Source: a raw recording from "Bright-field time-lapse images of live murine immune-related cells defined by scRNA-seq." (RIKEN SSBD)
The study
The depositors filmed single live mouse cells, then isolated each with an automated cell picker and profiled it by single-cell RNA sequencing, which gave its type. One set covers three cell lines (T cell, leukemia, hematopoietic progenitor), apparently imaged as a mixture (inferred from the file name); another covers primary blood CD4+ T, CD8+ T and B cells.

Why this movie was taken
It is one of many recordings pairing a cell's appearance over time with its sequenced type, and was not chosen for any event. This cell was typed as the hematopoietic progenitor line. No treatment or stimulus is recorded; medium, temperature and substrate are unknown. Greyscale transmitted light, Nikon Ti2-E inverted microscope, 20x objective, one focal plane, no fluorescent marker; brightness is optical contrast and depends on focus. 30 frames, 1 min apart, 0 to 29 min. The field is a 32 x 32 µm crop, enlarged 4x to 0.08 µm per pixel, with fixed contrast and no frames dropped or averaged. The crop appears re-centred on the cell in each frame (inferred), so travel across the dish cannot be read. No clock or scale bar is printed on the two frames shown.

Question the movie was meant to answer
No specific question is stated for this movie; a neutral one is how the cell's outline, size and internal texture look from minute to minute, and whether they change over 29 min.

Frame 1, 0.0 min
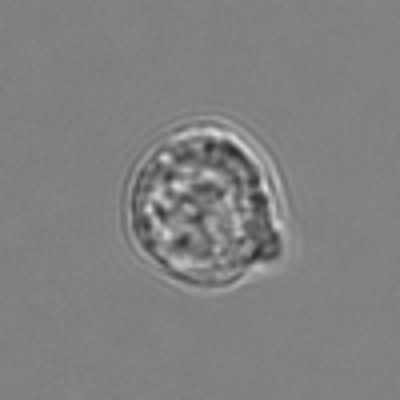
This is a single mouse hematopoietic progenitor, typed by sequencing after filming: a blood-forming line cell of the kind that normally grows in suspension, with a large nucleus in a modest rim of cytoplasm. Beneath its membrane, an actin-myosin cortex holds tension against internal pressure and rounds the cell up. Local actin assembly can push out a protrusion, while local weakening or detachment of the cortex can let a bleb swell. Motors and diffusion keep organelles moving inside. With no label or recorded stimulus, the movie probes how this resting behaviour shows in outline, size and texture over 29 min, to set beside the cell's transcriptome.

At the start the cell looks intact, about 12 µm across, with a sharp, continuous margin over most of its circumference and no cleavage furrow. It is not fully symmetric: one flank is flattened and ends in a stubby, dense projection about 2 µm long, while a smooth, granule-poor crescent lies along the neighbouring edge. The projection may be a small pseudopod, a uropod-like rear or a bleb, or even attached material; one frame cannot decide. The coarse mottling probably combines chromatin, nucleoli, mitochondria and vesicles, but the nuclear boundary is not clear in this focal plane.

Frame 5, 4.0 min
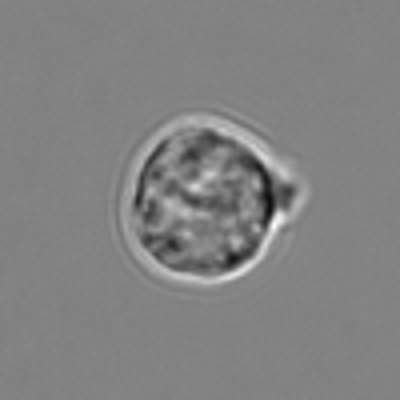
The progenitor is actively reshaping its cortex, remodelling one protrusive site while the rest of the body repeatedly deforms and rounds up again. By 1 min the stub has become a broad cone and the opposite flank is drawn to a blunt point. It flattens to a low cap at 2 min, swells into a rounded lobe continuous with the cytoplasm at 3 min, and narrows to a knob about 2 µm long at 4 min, beside a nearly circular body. That continuity makes attached material less likely than I first allowed.

Actin assembly, or pressure pushing membrane through a weakened cortex, probably drives each expansion, with myosin contraction pulling it back. Blebs in other cells rise and retract within a minute or two, so this could be one lasting pole or successive blebs. The site also shifts around the margin, by relocation or cell rotation. The internal mottling rearranges too, but focus changes prevent tracking organelles or judging volume.

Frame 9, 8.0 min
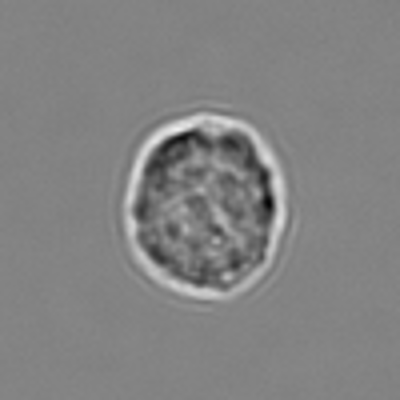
The progenitor first turns as a whole, then draws most of its protrusion back and deforms more broadly. Between 4 and 5 min a dark internal band and the knob turn together by about 20°, so the knob's small shift is mainly cell rotation, not travel along the margin. The knob has also widened into a cone, so its cytoplasm and membrane are probably being drawn in as cortex rebuilds and contracts there. A shallow bulge stands on the adjoining flank at this time, with a dark arc beneath it. That arc could be old cortex left under a bleb, or just a membrane fold.

At 6 min only a small, dense corner with a step on one side remains, some 65-70° farther round, beside a flat flank that ends in a second corner. At 7 min the body is rounder, with a low, faint cap again bordered by a step. Corner and cap could be one site carried round by further rotation or successive short-lived protrusions; the interior no longer matches from minute to minute, so neither is favoured.

By 8 min the cell is oval, about 13 by 11 µm, with a small dent at one end but no opposed furrow to suggest division. Uneven cortical tension or a turned cell could explain this shape; swelling cannot be judged from one plane.

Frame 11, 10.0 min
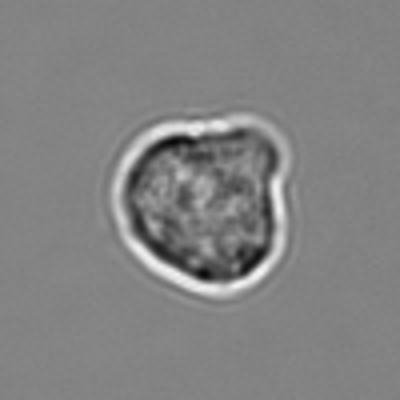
The progenitor starts another round of protrusion, ending its oval phase with a new broad lobe. At 9 min the body has become blunt-cornered, with a smooth, granule-poor bulge on one flank and a faint doubled margin farther along the same side. By 10 min that bulge has flattened, while a rounded lobe about 4-5 µm wide stands near the doubled margin, set off by a notch on one side and a shallow dip on the other. The doubled margin may have been the lobe's beginning, but cell rotation could also have carried the bulge there.

Cytoplasm probably moves into the lobe where the cortex yields or new actin pushes outward, while myosin tension holds in the neighbouring margin. The lobe's grainy texture continues into the body, so it is not a clear, organelle-free bleb, though an older, refilled bleb or a pseudopod would both fit. The indentations sit at the lobe's base rather than around the cell's middle, which argues against division.

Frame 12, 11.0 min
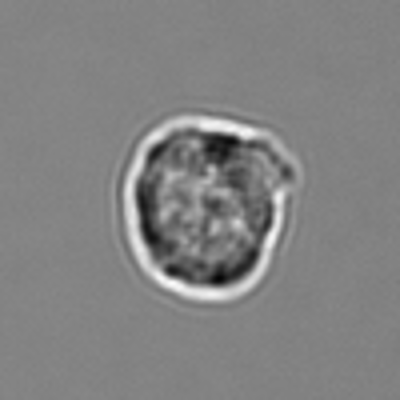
The progenitor is pulling most of its new lobe back into the body within a minute, leaving only a small pointed remnant. The rounded lobe of 10 min has become a sloping shoulder ending in a hooked tip that projects about 1 µm past the margin. The dip on one side of its base has filled out, while a sharp notch remains under the tip. Cortical actin and myosin probably reassembled under the lobe and contracted, returning its cytoplasm to the body; a lobe tilting out of the focal plane could look similar, and the tip's weak edge contrast suggests that it is thin or partly out of focus.

Faint curved lines run beneath the shoulder, perhaps membrane folds left as the surface shrinks or cortex from the earlier lobe base, though optical fringes are possible. The straight flank opposite the lobe has also become convex, so tension seems to be evening out around the body. Rise and retraction over one to two minutes fit a bleb-like cycle, but do not exclude a pseudopod.

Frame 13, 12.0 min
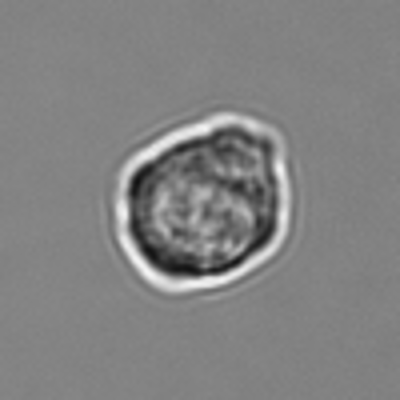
The progenitor finishes absorbing the pointed remnant, but the same corner stays deformable and now carries a broad, low bulge. The hooked tip and the notch beneath it are gone, leaving a continuous margin there, while a cap about 5-6 µm wide rises only slightly from the body, with a small step at one end. Contracting cortex probably drew in the tip while neighbouring cortex yielded to pressure or new actin assembly; the tip merging into a widening base, or a slight cell rotation, would look similar. The flanks beside the cap and opposite it have straightened, so the evening-out of tension I suggested at 11 min did not last.

Inside, a rounded, mottled region about 8 µm across is now better outlined by curved edges, and is probably the nucleus. It lies off-centre, with a grainy pocket, probably cytoplasm with organelles, between it and the cap. Such a pocket could supply cytoplasm for repeated protrusion on this side, but a change in focus or cell tilt may also have revealed it.

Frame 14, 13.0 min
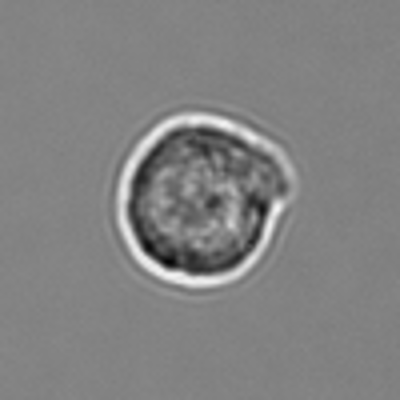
The progenitor gathers its broad cap into a lopsided lobe while the rest of its body rounds up. The angular flanks of 12 min have become an almost circular arc, so cortical tension has probably evened out everywhere except at the lobe, which stands about 1.5 µm beyond that arc. One side slopes smoothly into the body, but the other drops into a sharp notch, perhaps where cortex stays firmly attached and contractile beside a yielding patch.

The lobe lies farther round the margin than the cap did. In some other cells, blebs travel around the edge as membrane peels from cortex on one side and cortex rebuilds on the other; that would fit here, but so would cell rotation or a pseudopod. Grainy texture runs into the lobe, suggesting that cytoplasm fills it. The probable nucleus is less clearly outlined, and a dark spot near its centre could be a nucleolus, an overlying vesicle or a focus effect.

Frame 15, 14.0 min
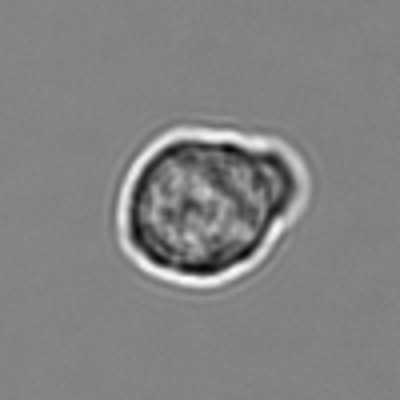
The progenitor keeps its lobe out for another minute, reshaping it into a more even, rounded lobe about 5 µm across its base while the body tightens beside it. The side that sloped smoothly at 13 min now has a shallow dent, so cortex has probably contracted at that shoulder; the sharp notch opposite has relaxed into a gentle concavity. The lobe stays at roughly the same corner, which gives little further support to the travelling-bleb idea.

Fine arcs cross the lobe's base, with a paler strip between them and its margin. They could be remnants of old cortex beneath lifted membrane, as in a bleb, but folds, organelles or optical fringes would also fit.

The nearly circular body of 13 min has become angular, with straight flanks, and about 1 µm narrower across the lobe's axis. Cortical squeezing could push cytoplasm lobeward, though tilt and the sharper, darker margin of a focus shift prevent judging volume. The central dark spot is no longer distinct, so it was not a stable landmark.

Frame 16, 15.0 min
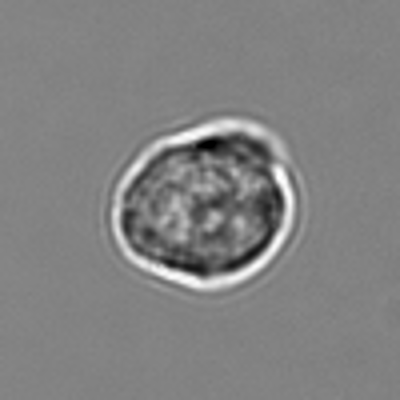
The progenitor spreads its compact lobe into a broad, low cap and shifts this protrusion about 4-5 µm around the margin within a minute. Both ends of the protrusion move the same way: the shallow shoulder dent of 14 min is now covered by the cap, while the flank where the lobe stood has become a smooth, convex edge. Cortex probably rebuilt and contracted on the trailing side while membrane lifted or actin pushed out ahead, which revives the travelling-bleb idea I had played down at 14 min. Rotation of the whole cell would carry both ends too, and the mottling offers no landmark to exclude it.

The trailing end stops at a sharp step, where the cap's weak edge seems to overlap the firmer flank, so this part is probably thin or out of focus. The body has also become more oval, with a blunt point opposite the cap, perhaps from uneven cortical tension or an older corner turned into view. No opposed furrow suggests division.

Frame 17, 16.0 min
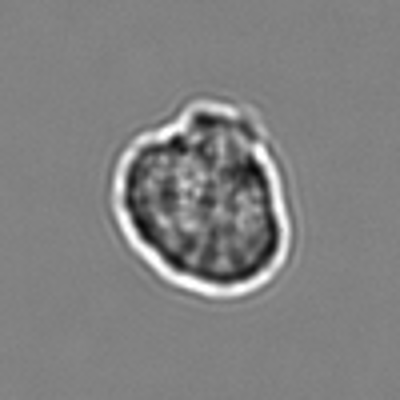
The progenitor pushes its low cap out into a taller, flat-topped lobe, about 6 µm across its base and 2 µm beyond the body. The shallow slope on its leading side has sharpened into a notch, so cortex probably stays attached and contracts there while membrane beside it yields to pressure or new actin.

Both ends of the protrusion have moved a further 1-2 µm or so around the margin in the same direction as before, but more slowly. The weak edge and step remain at the trailing end, so they probably belong to a thin or out-of-plane part of the protrusion rather than a passing focus change. This fits a travelling bleb, but small cell rotation would carry everything together too.

The body now lengthens toward the lobe and narrows across it, while the blunt point opposite has rounded off. Cortical squeezing could be driving cytoplasm lobeward; grainy texture and faint streaks continue into the lobe, although tilt could change these proportions.

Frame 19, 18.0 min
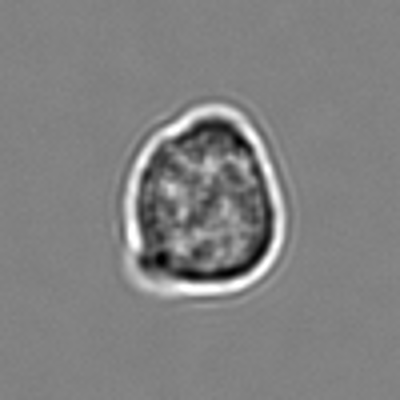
The progenitor draws its flat-topped lobe back into a smooth, blunt apex by 18 min, while a second weak spot opens near the opposite end. At 17 min the lobe was still out, with a pale, weakly outlined tip, and a short arc crossed its base. The arc may be old cortex beneath lifted membrane, though a fold or optical fringe would also fit. A minute later a firm margin encloses the apex and the trailing notch is gone, so cortex has probably rebuilt and contracted there.

The new site is a low, faint cap about 4 µm wide, with a sharp step in the margin and two dark spots beneath it, perhaps vesicles or folded membrane. Pressure from the contracting apex could have lifted membrane there. This jump does not fit a bleb travelling steadily round the edge; a separate bleb is likelier, though large rotation within the minute remains possible. The body is also narrower and pear-shaped, through squeezing or tilt.

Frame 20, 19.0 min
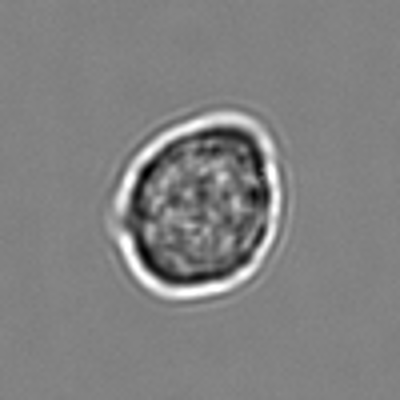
The progenitor closes its newest weak spot almost as soon as it opened, and its pear-shaped body relaxes toward an oval. The low cap of 18 min is gone and a firm, convex margin covers its site. About 4-5 µm farther round, only a small, faint point interrupts the edge. Cortex probably rebuilt and contracted beneath the cap, leaving a fold or a last pinch of membrane, much like the tip left at 11 min; a new small bleb would look similar.

The apex has broadened into a blunt corner and the dent on its shoulder has filled out, so tension is probably evening out there. Apex and weak spot both shift the same way round the cell, but the weak spot goes roughly twice as far, so rigid in-plane rotation alone does not explain the change.

The two dark spots have vanished from the cap's site, while another lies near the opposite flank beside thin parallel lines. Vesicles, folds, tilt or focus could account for these, so they cannot be tracked.

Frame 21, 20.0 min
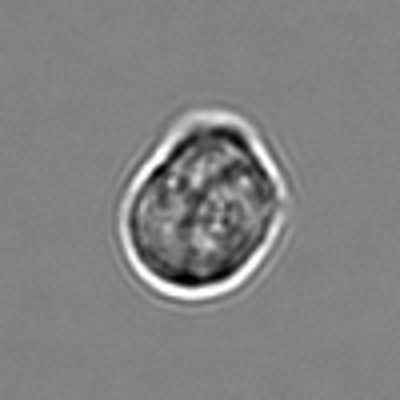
The progenitor seals the faint point left at 19 min and pushes its blunt corner into a broad lobe about 5 µm across. A smooth, firm margin now covers the old point, which supports my reading of a last pinch of membrane being drawn in. A shallow dent marks one shoulder of the lobe, the other flank is straight, and the far end of the body is evenly rounded. The body keeps nearly its full length but narrows by about 0.7 µm, so cortical contraction at the flanks could be driving cytoplasm into the apex, where the pale, soft margin with a faint arc beneath suggests yielding membrane or a tip leaving focus; tilt could narrow the outline too.

A new small break interrupts the margin almost opposite the sealed point. It could be a fresh weak spot or fold, but a roll of the cell about its long axis could bring the same point to the other side, since the apex moves only about 2 µm. The coarser internal mottling, with a cluster of dark spots, would fit such a roll, organelle movement or a changed focus.

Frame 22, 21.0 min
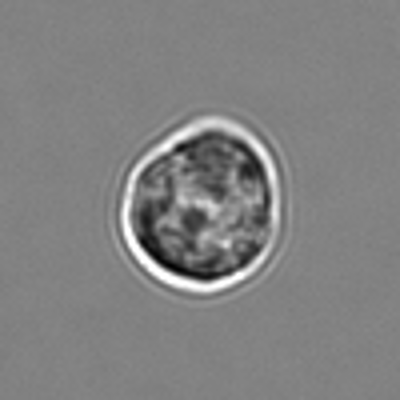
The progenitor draws its broad lobe back into a low, blunt corner, becoming rounder and about 1-1.5 µm shorter along the lobe's axis. The straight flank beside the lobe has filled out into a smooth convex curve, while the opposite shoulder stays straight with a faint dent. Cortex has probably contracted over the apex and returned cytoplasm mainly toward the filled flank, with tension evening out on that side only. Tilt could also shorten the outline.

The small break is replaced by a longer stretch of faint but continuous edge, a little farther round the same flank. Membrane is closed there, but the cortex may still be thin, or the stretch may lie out of the focal plane, so neither a resolved fold nor an abortive bleb can be excluded.

Inside, the cluster of small dark spots has given way to coarser patches and one dark body about 2 µm wide near the centre. It could be a nucleolus, grouped organelles or a focus effect, and the similar spot seen at 13 min did not last.

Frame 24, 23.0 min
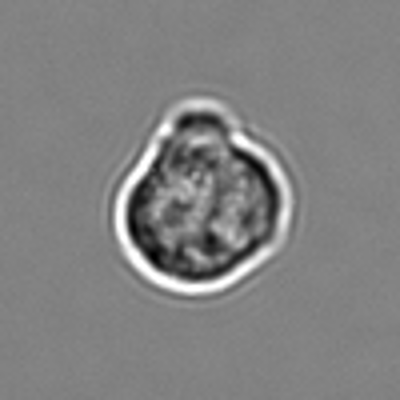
The progenitor starts another protrusive round at the same apex, first yielding broadly and then concentrating the push into a distinct lobe. By 22 min the low corner has swollen into a wide dome, with a sharp step only on the previously straight shoulder. A minute later notches flank both sides of a smooth, rounded lobe about 4-5 µm wide that stands roughly 2 µm beyond the body. Cortex has probably tightened into a collar at the base while pressure or new actin pushes the apex outward.

The lobe's tip looks more uniform than the body, and a pale crescent with fine arcs crosses its base. A fresh bleb lifting off old cortex fits best, though folds or optical fringes could mimic it. Return to this apex suggests a lasting weak spot or pole rather than random blebbing.

The body also looks about 1 µm wider, so squeezing alone does not explain the lobe; flattening, tilt or focus may contribute. A dark patch persists near the centre, but it fades and the mottling around it does not carry over from minute to minute, so the views need not show one nucleolus or organelle cluster.

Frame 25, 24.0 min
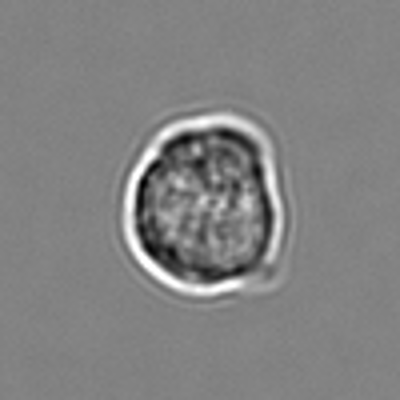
The progenitor draws its narrow lobe back into a broad, low dome, about 8-9 µm across, while a small weak spot opens toward the other end of the body. The collar-like notches of 23 min have widened into shallow shoulders, so the base has probably relaxed as cortex rebuilt and contracted over the tip. Fine arcs remain beneath one side of the dome, perhaps folded membrane or old cortex.

The new site is a faint tab 2-3 µm wide interrupting the firm margin. It lies close to a blunt corner whose edge was already pale at 23 min, and small rotation could account for the shift. Retraction at the apex also coincided with a distant weak spot at 18 min, but this flank had begun to weaken while the lobe was still out, and its edge was faint at 20 and 21 min too. A recurrently weak stretch of cortex therefore fits at least as well as pressure sent from the retracting apex.

The outline is about 1 µm smaller in both directions, so the cell may have rounded up in depth or changed focus. The dark central patch is gone, weakening my nucleolus reading.

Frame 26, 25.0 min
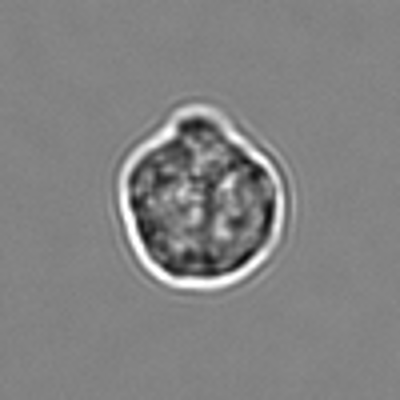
The progenitor concentrates its broad dome into a short knob at nearly the same apex and mostly seals the weak spot near its other end. The knob is about 4 µm wide and stands roughly 2 µm beyond two sloping, almost straight shoulders. Cortex has probably contracted along the dome's flanks, forcing cytoplasm into a narrower outlet. Unlike the smooth lobe of 23 min, the knob is grainy with a dark tip, which suits an organelle-filled pseudopod or a bleb regaining cortex; a narrow bleb rising again would also fit.

A convex margin now covers the faint tab, so membrane there was probably drawn back as cortex rebuilt, unless the cell rolled it out of view. The edge stays a little fainter on this flank. It paled while the apex was extended at 23 min and reseals as the apex extends now, so its state does not follow the apex in a fixed way.

The rest of the body is rounder. A dark band inside could be a nuclear fold or an organelle boundary, and no furrow meets it at the margin.

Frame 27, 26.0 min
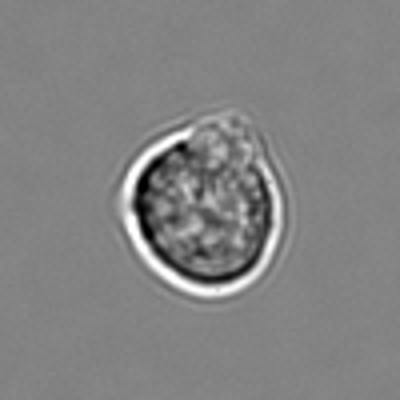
The progenitor spreads its narrow knob into a broad, granular cap about 6 µm across, with its peak displaced some 2-3 µm round the margin. The sloping shoulder on the side it left has filled into a smooth convex flank ending in a sharp step, while the cap runs almost straight into the flank ahead. Cortex has probably rebuilt and tightened behind the protrusion as membrane yielded or actin pushed out ahead, much as at 15 min, although rotation of the cell would also move the peak.

Small granules reach nearly to the cap's edge, so organelle-bearing cytoplasm probably fills it. That suits a pseudopod or an older, refilled bleb better than a fresh, clear one. The cap's edge is faint beside the firm margin elsewhere, so it is probably thin or tilted out of focus.

The rest of the body has smoothed into an oval as tension evened out. The dark internal band is no longer distinct, so it was not a stable boundary in this plane.

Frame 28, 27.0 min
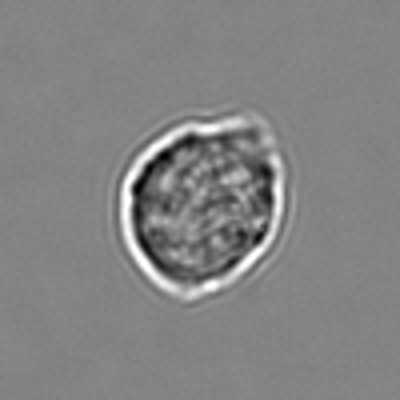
The progenitor reseals most of its broad cap from the trailing side, leaving a small corner about 2-3 µm wide that has moved another 2 µm or so round the margin in the same direction as before. A firm, dark-lined edge with a shallow dent now runs where the granular cap had only a faint outline, so cortex has probably rebuilt and contracted there, returning cytoplasm to the body. The corner's edge is still weak, perhaps because its cortex is thin or it lies out of focus.

The cap's trailing end advances about 4 µm but its leading end only about 1 µm, which suits closure from behind more than a protrusion travelling intact. The far end, evenly round before, has drawn to a blunt point beside a straightened flank. That point could mark uneven tension, or an older corner turned into view. Modest rotation may therefore contribute, but rigid in-plane rotation cannot shrink the cap; a roll or focus change might.

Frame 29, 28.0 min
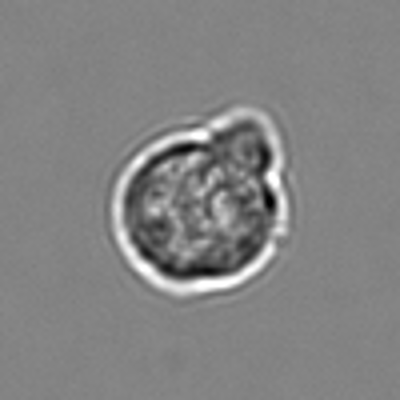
The progenitor turns the small weak corner left at 27 min into its next lobe, so the resealing I described then closed only part of the site. Within a minute the lobe has widened to about 6 µm at its base and stands roughly 2.5 µm beyond a body that has rounded up, its straight flanks and far point largely smoothed away. Notches on both sides suggest a collar of attached, contracting cortex, with pressure or new actin expanding the membrane between them, though cell tilt could exaggerate the lobe.

A fairly continuous edge surrounds the lobe, and a faint ring about 2 µm wide lies inside. The ring could be a vesicle or other organelle carried in with cytoplasm, or just an optical fringe. The collar sits off to one side, not round the middle, which argues against division.

About 4-5 µm from the nearer notch, a small break with a faint tab interrupts the firm margin, on the same flank as the faint edges of 20-24 min. It is probably a minor bleb or fold, and it appears as the lobe extends. That fits a recurrently weak stretch of cortex better than a link between retraction and distant weak spots, although rotation leaves it unclear whether this is the same membrane.

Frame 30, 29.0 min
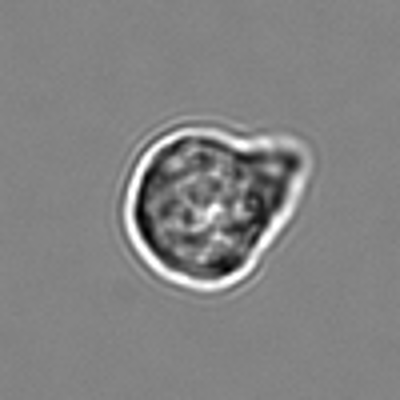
The progenitor ends the movie mid-cycle, drawing its rounded lobe into a tapered cone rather than taking it back in. The cone stands about 3.5 µm beyond a body that is nearly circular elsewhere and about 0.7 µm narrower, so contracting cortex could be squeezing cytoplasm into it, though a focus change may exaggerate this. Its pale, soft tip is probably thin or tilted.

The tip has swung about 30° round the cell, or 3-4 µm along the body's margin, and the trailing notch about 20-25°, or 2-2.5 µm. Ahead, the notch has opened into a long, nearly straight flank and the small break is sealed under firm margin. Rotation of the whole cell could therefore supply most of the swing, with yielding membrane or new actin widening the leading side. A small dark ring now lies near the cone's base, but cannot be matched to the earlier one.

Over 29 min the cell repeatedly protrudes and rounds up without dividing, and nearly every clear protrusion has risen from the same third of its margin. That favours a lasting pole, which could still act through successive blebs.

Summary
This hematopoietic progenitor keeps reshaping its surface while its body remains about 11-13 µm across. An actin-myosin cortex probably holds the body round under tension, while local cortical weakening or new actin assembly lets cytoplasm push outward. Cortex then probably rebuilds and contracts, drawing the protrusion back.

A dense stub at 0 min became a lobe by 3 min, narrowed to a knob and shrank to a small corner by 6 min; between 4 and 5 min the whole cell turned by about 20°. Another lobe rose at 10 min and shrank to a low cap by 12 min. From 13 min this corner formed a longer-lasting lobe, which shifted round the margin at 15 min and settled into a blunt apex by 18 min. Further lobes or caps followed at 20, 22-23 and 25-26 min. The last lobe rose at 28 min and had become a cone about 3.5 µm long at 29 min, still extended when filming ended. Small, faint caps or breaks also opened elsewhere, as at 18 and 24 min, and the clearest closed within a minute or two. The cell did not divide.

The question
The movie answers the neutral question partly. It answers it clearly for outline: the cell changes shape nearly every minute, between near-round (13 min, and apart from its cone at 29 min), angular (12 min), pear-shaped (18 min) and broad-domed (24 min), with lobes at 10, 23 and 28 min. Projected size varies by about 1 µm without a sustained trend, but one plane cannot give volume. Texture stays mottled and rearranges: apart from 4 to 5 min, the interior matches from one minute to the next no better than between distant frames, through organelle movement, tilt or focus. Edge contrast rises about fourfold over the first 16 min, so focus drifts and the coarser later texture is not firm evidence of a change inside the cell. The probable nucleus is best outlined at 12 min. Among three other progenitor recordings, one cell makes lobes of similar size and two stay nearly round with low corners, so this vigour is not shared by every cell of the line.

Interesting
1. Nearly every clear protrusion, from 0 to 29 min, rises from the same third of the margin as seen in the dish. This suggests a lasting pole or weak cortical patch that may work through repeated blebs or pseudopods; my confidence is moderate, because slow or out-of-plane rotation is mostly unmeasured and the crop is assumed not to be turned. The other strongly lobed progenitor also favours one side. Volumetric imaging with labelled myosin and ezrin-family linkers, plus a fixed surface landmark, would test it.

2. Some protrusions seem to close on one side while yielding on the other (15, 26-27 min). Membrane may peel from cortex ahead as cortex rebuilds behind, as in travelling blebs elsewhere. My confidence is low to moderate: unequal movement of the two ends at 27 min argues against rotation alone, but the cell did turn between 4 and 5 min. Membrane and actin markers filmed every few seconds would separate blebs from pseudopods.

3. A second flank shows a faint or broken edge at 20, 21, 23, 24 and 28 min, while the main protrusion is variously extending and retracting. A recurrently weak stretch of cortex fits this better than a pressure surge from each retraction, although in some cell types relieving pressure at one site does reduce blebbing elsewhere (PMC3989058). My confidence is low, since thin or tilted membrane also looks faint. Faster imaging of many cells, local cortical ablation and myosin inhibition would test it.

